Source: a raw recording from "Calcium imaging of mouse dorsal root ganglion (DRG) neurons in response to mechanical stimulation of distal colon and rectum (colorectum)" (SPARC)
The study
The authors image whole DRGs ex vivo, still connected to the distal colon and rectum, to characterise how colorectal sensory neurons respond to mechanical and chemical stimuli and where they lie in thoracolumbar and lumbosacral ganglia.

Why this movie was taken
It is one of many recordings across ganglia, animals and stimuli, not chosen for its content. It shows the L5 DRG of a 20.1-week female in the zymosan group (treatment not explained). VGLUT2 sensory neurons express GCaMP6f (brighter when calcium rises); widefield. The stimulus, read from the file name, is fluid flow along the colorectal lining (mucosal shear; 20-30 ml/min in the record); onset times are not recorded. Only a small share of a ganglion's neurons serve the colon. Top: fluorescence as deposited, reduced in size. Bottom: same field, aligned, each spot's rise over baseline relative to its surroundings (black none, white 4%), lightly smoothed; it hides field-wide changes, and movement, focus shifts or debris can light it up. Rings or crescents there are probably dust. 175 frames, 0 to 34.8 s, one in 12 kept, so brief events may be missed. Scale not recorded; the record's frame rate does not fit this file.

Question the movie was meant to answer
Do any neurons in this ganglion change calcium during mucosal shear, and if so which, when and for how long?

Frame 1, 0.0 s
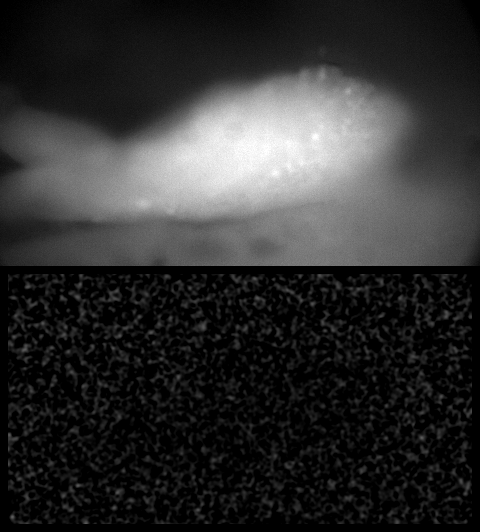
The L5 ganglion is at rest as far as this frame can show, with no neuron standing out above its baseline calcium. It holds the cell bodies of sensory neurons whose single axon splits, one branch running to a peripheral target and the other to the spinal cord. The swollen body is the ganglion, and it tapers into paler fibre bundles that are probably root or nerve.

Fluid dragging along the colorectal lining should deform mechanosensitive endings. If they fire, spikes travel up the axon, and those that invade the cell body open voltage-gated calcium channels, so GCaMP6f brightens there. Calcium in a cell body therefore reports spiking in a distant ending, with the rise and decay smoothed by the indicator. L5 may contain few candidates, or none: in a similar preparation of mouse L5 to S1 ganglia, only 7 of 791 responding colorectal neurons lay in L5, and all seven were high-threshold distension afferents rather than flow-responsive ones (PMC6513768).

Scattered bright cell bodies near the ganglion's blunt end and along its lower edge probably differ in GCaMP6f expression, resting calcium or depth; brightness alone does not show firing. The broad glow is probably out-of-focus neurons and axons plus tissue autofluorescence. The rise-over-baseline map carries only fine noise, weaker over the bright ganglion than over the dark bath. Whether flow has begun is unknown.

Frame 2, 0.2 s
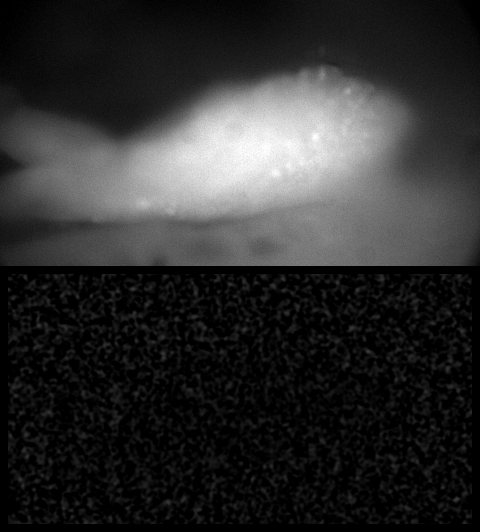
The L5 neurons stay at baseline over this interval: no cell body rises above its surroundings in the rise-over-baseline map. The same bright cell bodies sit near the blunt end and along the lower edge with much the same brightness, which fits the earlier reading that they differ in expression, resting calcium or depth rather than in firing. The map's grain has faded across the whole field, including outside the ganglion, so that is a change in noise and not in calcium.

This quiet says little about the colon's response yet. GCaMP6f in a cell body that fired a burst should stay bright for several tenths of a second, so a strong response would probably show in a frame like this, but one or two spikes could be lost in the out-of-focus glow. Flow may simply not have started.

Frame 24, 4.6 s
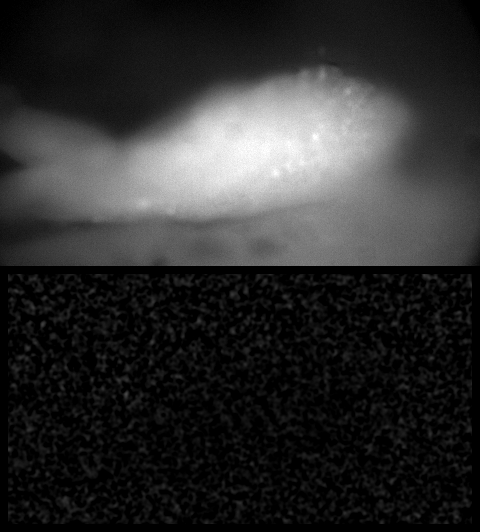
The L5 neurons remain quiet for these four and a half seconds. No cell body rises above its surroundings and stays up: the faint specks in the rise-over-baseline map change from frame to frame and are stronger outside the ganglion than within it. A neuron firing a sustained train should keep calcium entering its cell body and hold GCaMP6f bright across neighbouring frames, so a strong, lasting response in the neurons in focus is unlikely here. Brief or weak firing, or firing in deeper neurons, could still be missed.

The preparation also lies almost still: the ganglion drifts by only a small fraction of a cell body's width and its cell bodies keep their sharpness within frame-to-frame noise. Nothing yet shows fluid being driven through the gut, although a smooth flow need not move the ganglion.

The silence fits either flow that has not started or an L5 ganglion with few colorectal afferents; these frames cannot separate the two.

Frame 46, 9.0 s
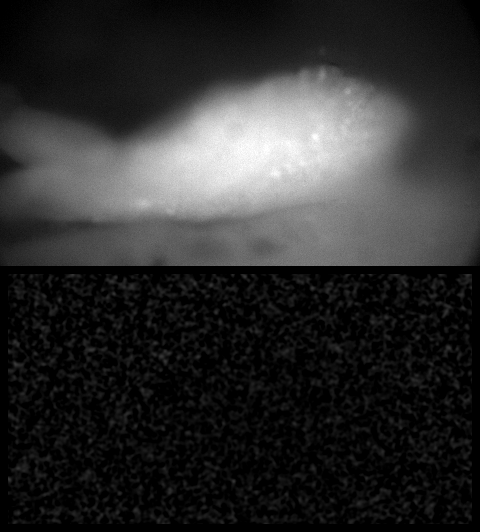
The L5 neurons stay at baseline through nine seconds: no cell body rises above its surroundings and holds there, and the map's faint specks still change from frame to frame. Newly started, sustained firing in a well-focused neuron would probably have kept GCaMP6f raised across several neighbouring frames, so the quiet argues against strong new firing. It does not exclude steady firing that began before the recording, because constantly raised calcium would be absorbed into the baseline. Sparse spikes or deep neurons remain undetectable.

The first mechanical event comes at 8.6 s, when the whole ganglion and the tissue below it jerk together by about a twentieth of a cell body's width and spring back by the next sampled frame. The tissue had been almost still until then. This is movement, not calcium, but it could mark fluid starting to move through the attached gut. A single jerk could also be handling.

Up to that point the stretch is probably pre-stimulus rest, so its quiet cannot be counted as a failure to respond to shear.

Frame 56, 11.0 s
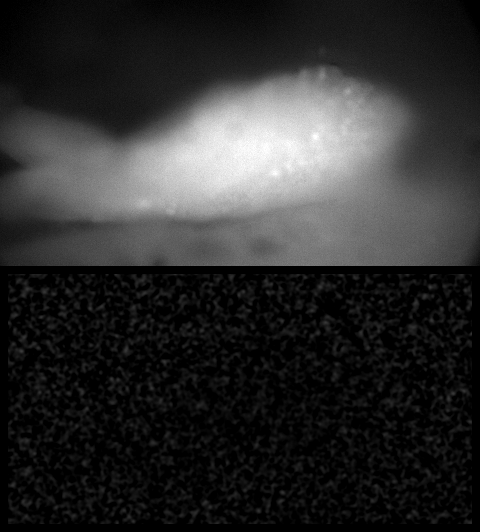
The L5 neurons show no detectable calcium response between 9 and 11 s, although the preparation is now being shaken. After the jerk at 8.6 s the whole ganglion is displaced again at 9.2, 9.8 and 10.4 s, each time by about a twentieth of a cell body's width and back again. Handling would hardly be so regular, and the tissue was nearly still before. The jerks are therefore probably pump pulses reaching the ganglion through the chamber or attached gut, which would put flow onset near 8.6 s. Another flow recording of this ganglion shows the same kind of train after a still start, whereas a distension recording shows slow, held shifts instead.

No cell body rises above its surroundings in the rise-over-baseline map and holds there at this onset, and the faint grain inside the ganglion is no stronger than outside it. If the timing is right, flow-sensitive endings would be expected to fire hardest about now, so any colorectal neurons in focus here are responding weakly, too briefly for the sampled frames, or not at all.

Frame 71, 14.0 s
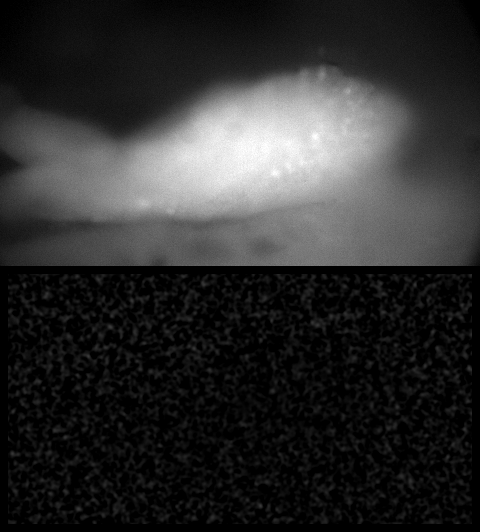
The L5 neurons again show no calcium response between 11 and 14 s, while the small jerks of the whole ganglion continue, at 11.4, 12.0, 13.0, 13.4 and 14.0 s among others. No cell body rises above its surroundings and stays up, and the rise-over-baseline map keeps the same shifting grain. Pulsed flow is thus probably still running, and it has not driven sustained, strong new firing in any well-focused neuron here.

One faint patch appears near the upper margin of the blunt end at 12.0 s and is gone by the next sampled frame. It falls on the small dim speck just outside the tissue edge, not on a cell body, and it coincides with one of the jerks. At that moment the speck sits slightly closer to the ganglion than usual, so it is probably loose material or a loose cell swinging in the bath. It is not good evidence of a neuron firing.

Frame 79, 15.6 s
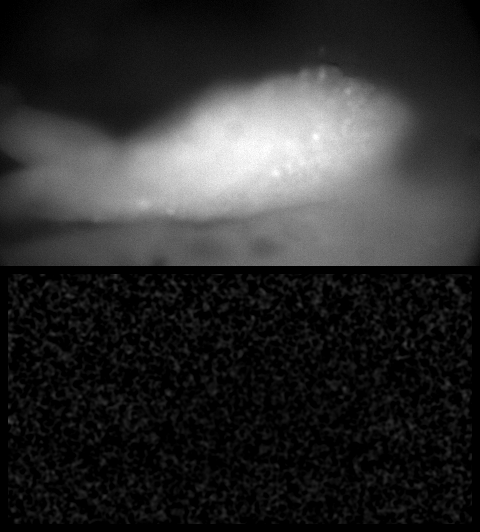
The L5 neurons stay at baseline calcium from 14 to 15.6 s: no cell body rises above its surroundings, and the specks in the rise-over-baseline map do not persist at any one place. The whole ganglion jerks again at 14.4 and 15.0 s, so pulsed flow is probably still running, and the neurons in focus do not follow it with any visible rise in calcium.

The grain is finer and dimmer over the bright ganglion than over the dark surroundings, as expected where more light is collected, so a clear rise in a well-focused neuron should be easier to see there. However, glow from neurons and axons above and below adds to each cell's baseline and dilutes its fractional change, so a modest GCaMP6f rise in a dim or deep neuron could still be hidden. The quiet therefore points to weak or absent drive of the focused neurons rather than proving that none responds to shear.

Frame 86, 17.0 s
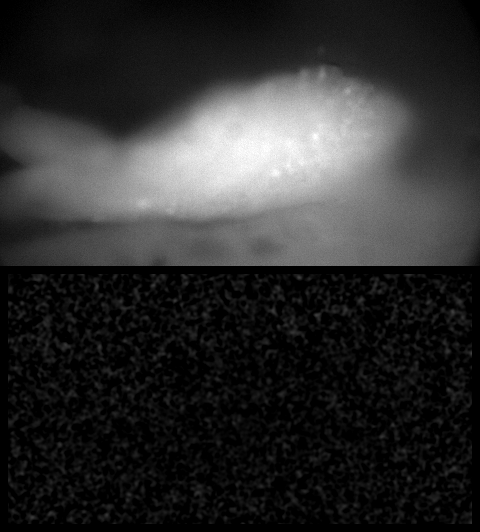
The L5 neurons show no detectable calcium response from 15.6 to 17.0 s. No cell body rises above its surroundings and holds there, and the strongest specks in the rise-over-baseline map change place between neighbouring frames. The ganglion is jerked as a whole at 16.0 and 17.0 s, moving all its cells together, as a pump pulse would; firing neurons would be expected to brighten individually, since only scattered cells here could serve the colon.

Flow has probably been running for about eight seconds. A flow-sensitive neuron that adapts quickly might have fired only briefly at its onset, so a short, weak response could have fallen between sampled frames. A slowly adapting neuron firing strongly through this interval should have shown if it was in focus and had not been firing all along.

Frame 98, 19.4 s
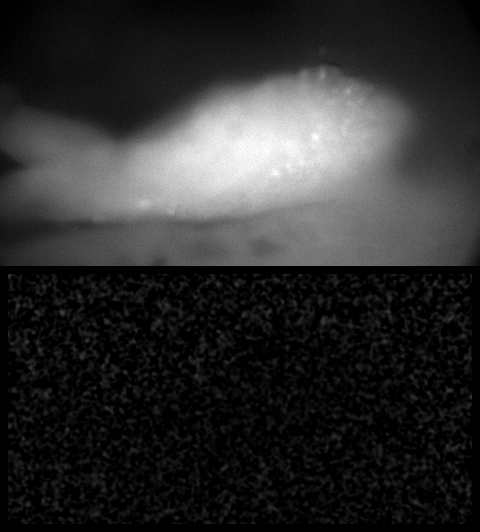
The L5 neurons show no convincing calcium response from 17.0 to 19.4 s, while the whole ganglion is jerked again at 18.0 and 19.0 s and pulsed flow probably continues. A faint smudge in the map at 19.0 s lies over the bath, beyond the small speck outside the blunt end's upper margin, where there is no tissue to fire. By 19.4 s a different faint patch is starting on the speck itself, where one appeared at 12 s. The speck has moved slightly toward the ganglion, as it had then, and no cell body inside the margin brightens. Swinging loose material explains this more easily than a neuron firing twice.

The cell bodies on the lower edge near the tapering end keep their brightness. Strong, lasting new firing in well-focused neurons remains unsupported some eleven seconds after the likely onset of flow.

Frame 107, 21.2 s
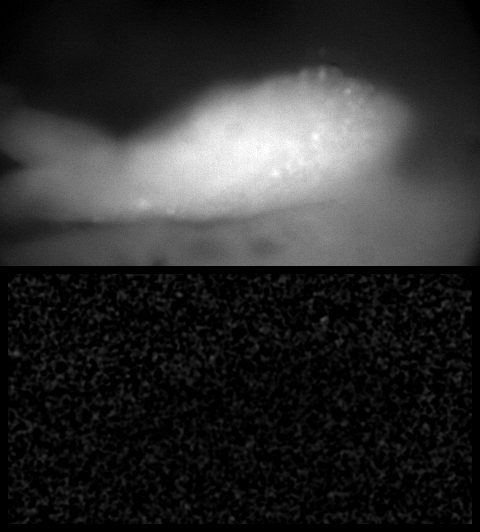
The L5 neurons show no convincing calcium response from 19.4 to 21.2 s: no cell body within the ganglion rises above its surroundings and stays up. The faint patch at the blunt end's upper margin peaks at 19.6 s, is lost in the grain from 20.0 to 20.8 s, and reappears weakly at 21.2 s. It maps onto the small speck just beyond the tissue edge rather than onto the row of cell bodies inside it. At both 19.6 and 21.2 s the speck sits closer to the ganglion than usual, by about a tenth of a cell body's width. The flicker is therefore probably movement of debris or a loose cell, and not a burst at that margin.

Whole-ganglion jerks recur at 19.6, 20.0 and 20.6 s, so pulsed flow is probably still running. Strong new firing in well-focused neurons remains unsupported under it.

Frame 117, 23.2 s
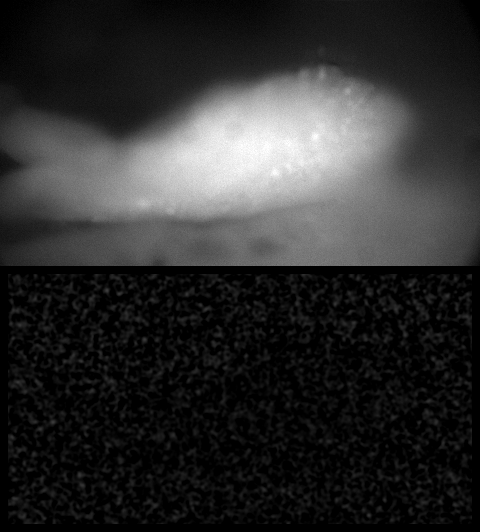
The L5 neurons show no detectable calcium response from 21.2 to 23.2 s: no cell body rises above its surroundings and stays up, and the grain in the rise-over-baseline map remains weakest over the ganglion. The faint patch at the blunt end's upper margin has dropped into the grain after 21.2 s, as the speck beyond the edge has swung back toward its usual place, while the cell bodies beneath it look unchanged. This supports loose material moving rather than a neuron firing.

The whole ganglion is jerked at 21.6, 22.6 and 23.2 s, so pulsed flow is probably still running. At about 22.2 s faint curved streaks appear briefly in the map beyond the blunt end, where there are no ganglion cell bodies. They probably mark a small movement of the preparation against fixed dust. They are one more sign of a moving preparation and do not date the onset of flow, since the jerks began near 8.6 s.

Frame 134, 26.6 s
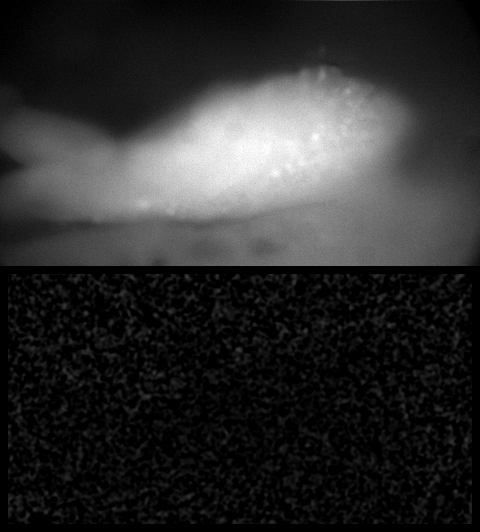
The L5 neurons still show no detectable calcium response from 23.2 to 26.6 s: no cell body rises above its surroundings and stays up. The map's largest changes lie mostly over the dark bath and tapering fibres rather than the rows of cell bodies, as noise would. A faint speck on the ganglion's upper margin at 26.6 s barely exceeds this grain, has no distinct cell body beneath it, and is absent at 26.0 s, so it would count as firing only if it persisted.

The ganglion is jerked as a whole at 24.2, 25.2 and 26.2 s, with its cell bodies no sharper or softer than before. If these jerks are pump pulses, flow has now run for about eighteen seconds without a strong, sustained response in any well-focused neuron. A slowly adapting, flow-sensitive afferent in this focal plane should have shown itself by now, unless its calcium rise was diluted by surrounding glow.

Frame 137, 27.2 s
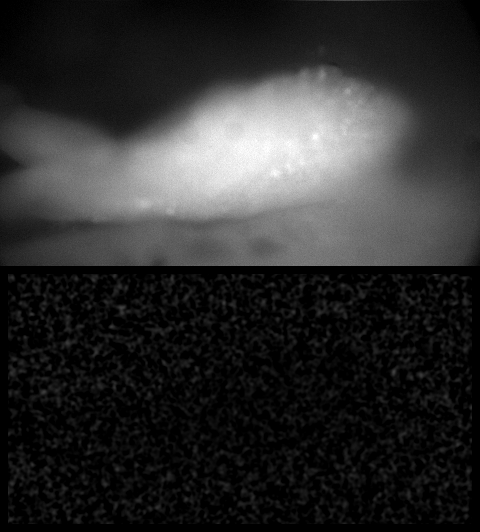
The L5 neurons stay at baseline calcium from 26.6 to 27.2 s: no cell body rises above its surroundings and holds there. The faint speck on the ganglion's upper margin at 26.6 s does not persist into the following frames. Calcium from a strong burst would probably have kept GCaMP6f raised in a cell body for longer than one sampled frame, so the speck is better read as noise. A very weak, brief event cannot be excluded.

The whole ganglion jerks once more at 27.2 s, so pulsed flow is probably still running, and the small cell bodies near the blunt end and along the lower edge keep their brightness through it. The interval is too short to add much about shear: there is still no strong new firing in well-focused neurons.

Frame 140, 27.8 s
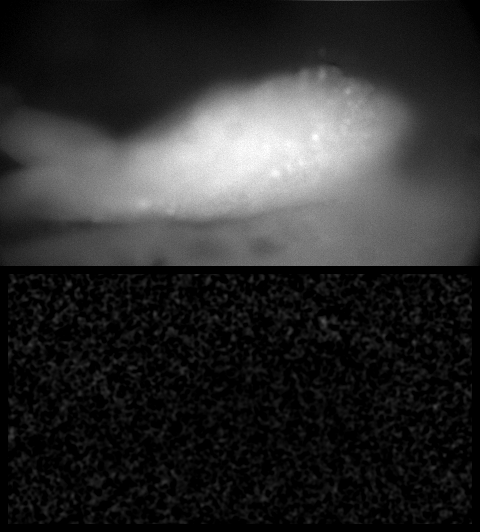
The L5 neurons still show no convincing calcium response from 27.2 to 27.8 s: no cell body within the ganglion rises above its surroundings. The one local change is the faint patch at the blunt end's upper margin, weak at 27.6 s and slightly clearer at 27.8 s. It again maps onto the small speck just beyond the tissue edge, which now sits a little closer to the ganglion, while the cell bodies inside that edge do not brighten. Shifting debris or a loose cell therefore remains a better explanation than a neuron firing repeatedly at this margin.

The speck moves relative to the ganglion, beyond the shared jerks, so it is probably not firmly attached. Strong new firing in well-focused neurons remains unsupported while pulsed flow is probably still running.

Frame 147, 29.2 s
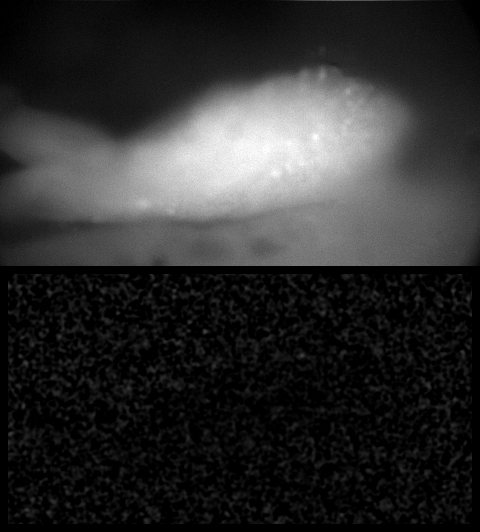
The L5 neurons show no detectable calcium response from 27.8 to 29.2 s: no cell body rises above its surroundings and stays up. The faint patch at the blunt end's upper margin weakens at 28.0 s and is lost in the grain by 28.2 s, and the speck beyond that edge sits slightly farther from the ganglion at 29.2 s while the cell bodies beneath it look unchanged. Signal that comes and goes with the speck's position again fits debris or a loose cell, not a neuron firing.

One weak speck lies over the ganglion's interior at 29.2 s, but a similar one lies over the bath, and no distinct cell body brightens there, so it would need to persist to count as firing. The whole ganglion is jerked again at 28.8 s, so pulsed flow has probably now lasted some twenty seconds without strong new firing in the well-focused neurons.

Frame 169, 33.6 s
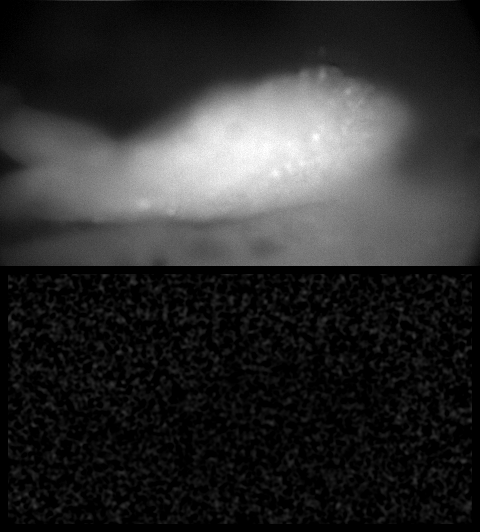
The L5 neurons stay at baseline calcium from 29.2 to 33.6 s, with no cell body rising above its surroundings and staying up. The weak interior speck at 29.2 s does not persist, so it was probably noise. The last jerk of the whole ganglion comes at 29.8 s; afterwards it lies as still as in the first eight seconds. The pump has therefore probably stopped, which would give about 21 s of pulsed flow. No neuron lights up at the end of this period, so there is no sign of a response to flow stopping either.

The patch by the loose speck at the blunt end's upper margin flickers faintly at 30.4 to 30.6 s and is gone by 31.4 s, while faint streaks at 32.8 s lie over the bath above the tapering end, where there are no neurons.

The focused neurons here were probably not strongly driven by flow, as expected if few colorectal afferents, and fewer flow-sensitive ones, sit in L5. Weak, brief or deep responses, and steady firing absorbed into baseline, remain possible.

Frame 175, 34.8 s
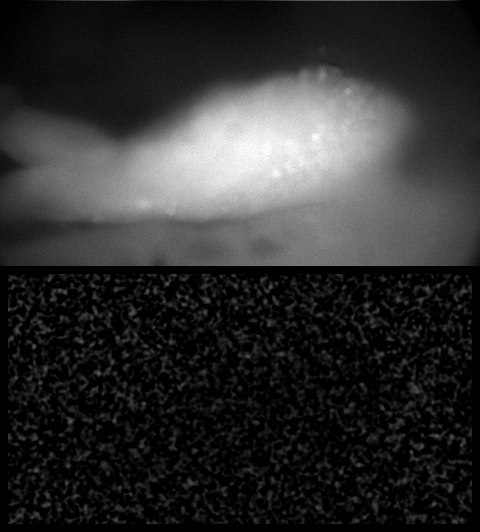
The L5 neurons end the recording at baseline calcium: from 33.6 to 34.8 s no cell body rises above its surroundings and stays up, and the preparation lies still. The rise-over-baseline grain strengthens abruptly in the last frame, but it does so over bath and ganglion alike, as in the first frame. That is probably temporal smoothing running out of neighbouring frames, not firing.

Across the sampled 34.8 s, then, no L5 neuron shows a convincing calcium response, so there is no responder to time. Averaged over about half a second, no distinct cell body rises by more than about 1%, and dips are as large, as noise would give. The ganglion as a whole fades by about 0.4%, so no shared rise hides behind the map either. Flow probably ran from about 8.6 to 30 s, so this is a real absence of strong responses in this focal plane: the colorectal afferents in focus were probably few, weakly driven by flow, or absent. The quiet cannot be linked to zymosan. Brief, deep or weak responses, and steady firing absorbed into baseline, remain possible.

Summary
The L5 ganglion holds cell bodies of sensory neurons that link peripheral targets to the spinal cord. If flow deformed colorectal endings enough to fire them, spikes reaching the cell body would open voltage-gated calcium channels and brighten GCaMP6f there. A whole ganglion can stay dark in such a test, because only scattered neurons serve the colon.

From 0 to 34.8 s, no cell body visibly rose above its surroundings and stayed up. The preparation did move: it was almost still until 8.6 s, then jerked repeatedly as a whole, by up to about a twentieth of a cell body's width, until 29.8 s, and then lay still. This is probably the pump, so flow probably ran for about 21 s. Bright cell bodies near the blunt end and along the lower edge kept their places, rank and sharpness, so they probably differ in expression, resting calcium or depth. A faint patch at the blunt end's upper margin flickered at about 12.0, 19.4–19.6, 21.2, 27.6–28.0 and 30.4–30.6 s, but it sat on a speck outside the tissue that moved relative to the ganglion, probably loose material. Stronger grain at 0 and 34.8 s covered bath and ganglion alike.

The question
No neuron showed a convincing calcium change, so there is no responder to name or time. The movie answers the question for strong, lasting activation of well-focused neurons: none occurred before, during or after the probable flow period, as the frames at 4.6, 11.0, 19.4, 27.2 and 33.6 s and the sampled frames between them show. In distinct cell bodies, half-second rises stayed within about 1%, no larger than dips, whereas recordings from S1 (distension) and T13 (flow) contain local rises of 2–5% by the same kind of measure. This agrees with earlier work in which only 7 of 791 responding colorectal neurons lay in L5, all of them high-threshold distension afferents (PMC6513768). It does not show that all of L5 is insensitive to shear. Flow timing is inferred from movement, one frame in 12 was kept, and one focal plane was imaged, so brief, weak or deep responses and steady firing absorbed into baseline remain possible. The whole ganglion faded by about 0.4%, so a field-wide rise is unlikely.

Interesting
1. The jerks offer a clock for the unrecorded stimulus. Another flow recording of this ganglion has a train of the same length, about 21 s, and a distension recording of it has four held shifts of about 5 s instead. I am fairly confident that they mark the stimulus, less so of the exact onset; two other flow recordings, from T13, lack such a clear train. Their true rate is too fast to read at this sampling. The full-rate file with a pump log would settle it.

2. Neighbouring neurons differ persistently in resting brightness. This could reflect GCaMP6f expression, resting calcium or depth. I am confident of the difference but not of its cause. A calcium-insensitive reference fluorophore, optical sectioning and calcium-free solution could separate these.

3. Distinct cell bodies cluster near the blunt end and lower edge, while the bright interior is diffuse. This is probably focus and not an axon-rich core: in another recording of the same ganglion, probably at a different depth, crisp cell bodies fill much of the region that is diffuse here. Many neurons were therefore poorly tested in this plane. A confocal stack plus retrograde tracing from the colon would show which cells are colorectal.

4. No neuron, whatever its target, showed a clear spontaneous transient. This could mean that L5 neurons are quiet at rest, or that they are unhealthy or poorly reported. I am fairly sure for large transients only. Longer full-rate recordings ending with nerve stimulation or high potassium, with and without zymosan, would test this.

